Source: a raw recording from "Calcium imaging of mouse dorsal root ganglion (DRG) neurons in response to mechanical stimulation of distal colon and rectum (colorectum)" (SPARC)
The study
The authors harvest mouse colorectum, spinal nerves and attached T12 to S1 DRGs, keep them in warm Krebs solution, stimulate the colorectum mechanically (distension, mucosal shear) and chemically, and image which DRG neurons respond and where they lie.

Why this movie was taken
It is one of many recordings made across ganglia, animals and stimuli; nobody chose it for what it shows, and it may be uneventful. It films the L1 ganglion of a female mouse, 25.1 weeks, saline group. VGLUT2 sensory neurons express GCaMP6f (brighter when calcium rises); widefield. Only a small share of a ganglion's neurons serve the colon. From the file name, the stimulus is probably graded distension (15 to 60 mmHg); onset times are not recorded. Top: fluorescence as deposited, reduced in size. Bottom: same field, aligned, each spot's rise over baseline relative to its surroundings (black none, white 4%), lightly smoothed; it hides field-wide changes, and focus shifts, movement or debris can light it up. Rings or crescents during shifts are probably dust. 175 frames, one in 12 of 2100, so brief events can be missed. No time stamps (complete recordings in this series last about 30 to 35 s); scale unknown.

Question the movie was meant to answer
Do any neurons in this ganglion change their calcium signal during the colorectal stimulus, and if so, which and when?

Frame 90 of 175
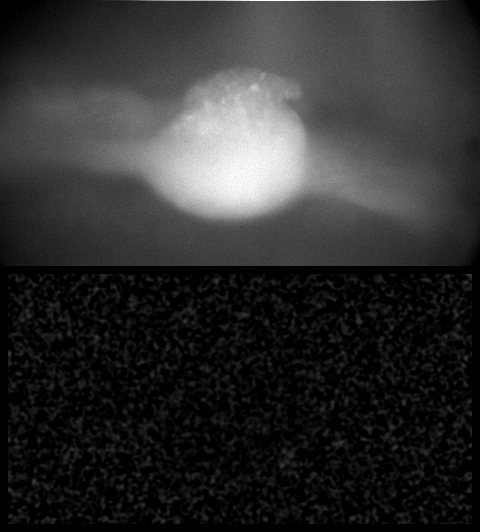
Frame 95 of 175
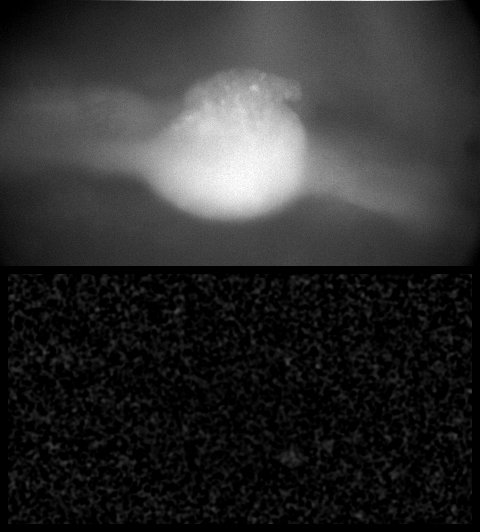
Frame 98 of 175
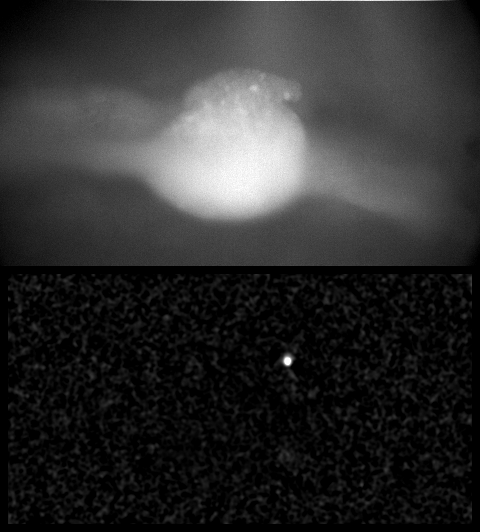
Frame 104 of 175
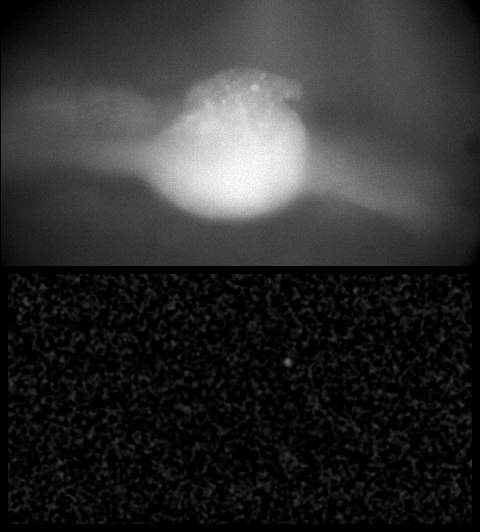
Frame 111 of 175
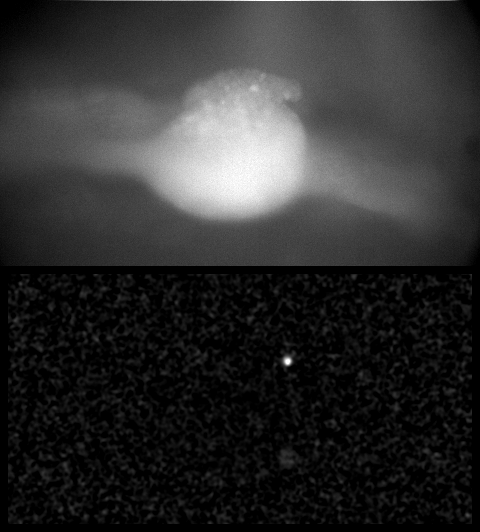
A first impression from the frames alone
The one clear responder fires in the probable second and third pressure steps but is silent in the fourth. The frames show compact, soma-sized rises at about frames 79-83 and 96-127, with neighbours level, then nothing above speckle while the ganglion holds its largest shift (about 128-151). My notes cite PMC6513768: afferents in mouse lumbosacral ganglia that answer 30 or 45 mmHg also answer 60 mmHg. If the shifts are pressure steps, this L1 cell does not follow that pattern. Inference only: the ending or axon may have adapted or entered conduction block, a slow potassium current may follow the earlier bursts, spikes may no longer invade the soma, the ending may prefer contraction or wall movement over pressure, or the activity may have been spontaneous. The calcium events are nearly certain; the link to pressure is not.

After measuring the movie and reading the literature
Sensory cell fires in mid-stretches, silent in largest
In one recording of a mouse ganglion still wired to the bowel, one nerve cell gave four short calcium bursts during what look like the second and third of four bowel stretches and no burst during the last, but a single trial with no pressure record cannot show that strong stretch is what it fails to answer.

First, what cannot be tested: there is no pressure record, repeat, descending series, unstimulated control or spike recording, so no cause of the silence is shown.

The observation itself holds for one cell in one recording. It gives four calcium transients, peaking at frames 80, 98, 110 and 118 (4.9, 11.7, 8.8 and 10.0%, noise 0.43%), and none in frames 128-151. They are visible in the untreated picture. Neighbouring texture is as sharp and as well matched then as before, so the cell did not go out of focus. Single-spike transients last about 1.3 s, so one-in-12 sampling should not hide ordinary ones. A residue of 0.42%, about 2.3 SD above control sites, remains in frames 136-151. It may be slow decay, but weak firing is not excluded.

The picture contains one-pixel correction jumps. Once undone, displacement forms four plateaus near 27-52, 61-86, 95-119 and 128-151, about 5 s each at 60 frames per second, like the published 15/30/45/60 mmHg steps. I read the edges by eye after seeing the trace; the pressures are inferred. On that reading 4 of 4 burst onsets fall in steps 2 and 3.

None of the five other movies gives a clear repeat. Two hold a weak look-alike: a cell in a second recording of this ganglion, one of whose bursts falls between steps, and an L6 cell that stops early. The more usual pattern is a response that grows at the last step: in the second recording one cell rises from 0.99% to 5.62%, another starts in step 4 and outlasts it. That recording may be another trial, so it does not prove what the gut received here.

Brief separate bursts suit a transiently firing afferent or one driven by wall movement. Splanchnic afferents are reported to adapt faster than pelvic ones, and this setup's published bath lists no nifedipine, unlike the earlier one, so the colon could contract. Against adaptation, bursts stay large to the end of step 3. Spontaneous bursting is nearly as likely: four random events would miss step 4 in 55% of cases and fall in some step in 11%. Tuning to middle pressures, block and a slow potassium current are not excluded.

The nearest paper opened, PMC6513768, has no class silent at 60 mmHg. What is new is one trial of one cell that does not fit, which is a reason to repeat the staircase, not a new class.

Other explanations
1. Spontaneous or stimulus-unrelated clustered bursting (about 35%). For: four random onsets miss a 24-frame step 55% of the time and circular shifts of the real train 65%; look-alike (a) bursts between steps. Against: quiet for 78 frames before and throughout after 118; all four onsets in two steps. Untested: no unstimulated control.
2. Tuning to middle pressures, conduction block or spike failure at the soma (about 12%). For: no burst with focus kept while displacement is greatest. Against: single ascending series confounds pressure with history; full-size bursts to the end of step 3; no signature of block.
3. Slow potassium current or other after-effect (about 7%). For: silence follows three large bursts. Against: 3 bursts within 24 frames are little reduced.
4. Low-rate firing in step 4 below detection (about 4%). For: the 0.42% residue. Against: it is within the reach of slow decay.
5. Movement, focus, debris, sampling or display artefact (about 2%). Against: texture, compact soma, calcium-like decay in the raw panel.

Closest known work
Nearest opened: PMC6513768, same method in L5-S1; HT cells answer 30, 45 and 60 mmHg, LT cells all four; afferents give few spikes per stimulus near threshold. Differs: no class quiet at the top step; L1 not studied; bath contained nifedipine. The reader cited it correctly. What is left as new: one trial of one L1 cell that does not fit the classes.
PMC7991386 (opened): same preparation including L1; same classes.
PMC6288476 (opened), review: faster adaptation in splanchnic than pelvic muscular afferents; mesenteric afferents often adapt rapidly. Differs: no loss of response between ascending steps in the passages read.
PMC13254814 (opened), bladder preprint: occasional afferents with constitutive firing inhibited by noxious stimuli. Differs: bladder, baseline firing.
PMC3791392 (opened): maintained calcium discharge in mouse rectal endings under maintained stretch with nifedipine; the opposite pattern.
PMC5739434 (not opened; abstract): examines bladder afferent firing against transient contractions; a lead only.

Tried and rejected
Loss of focus at 128-151: rejected. Missed brief spikes through 1-in-12 sampling: unlikely for spikes of usual size, since transients last 1.31 s, about 6 kept frames; weak ones not excluded. Could processing make it? The rise panel could invent a spot but the bursts are in the unprocessed panel; reduction in size and widefield overlap could mix two cells or dilute a small response, which was not testable. Saturation: core only. Lyr1 and Lyr2 as simultaneous planes: undecided; the L1 bursts were not seen in Lyr2 at lags -15 to +15, without a positive control for defocused light; displacement agrees best at lag 7 (r 0.88 dy, 0.82 dx), but the top-border ramp suggests a lag nearer 4 (by eye). So Lyr2 cells do not prove what the gut received in this trial. First registration failed for a software reason. A T13 blip at about 104 was set aside as likely debris.

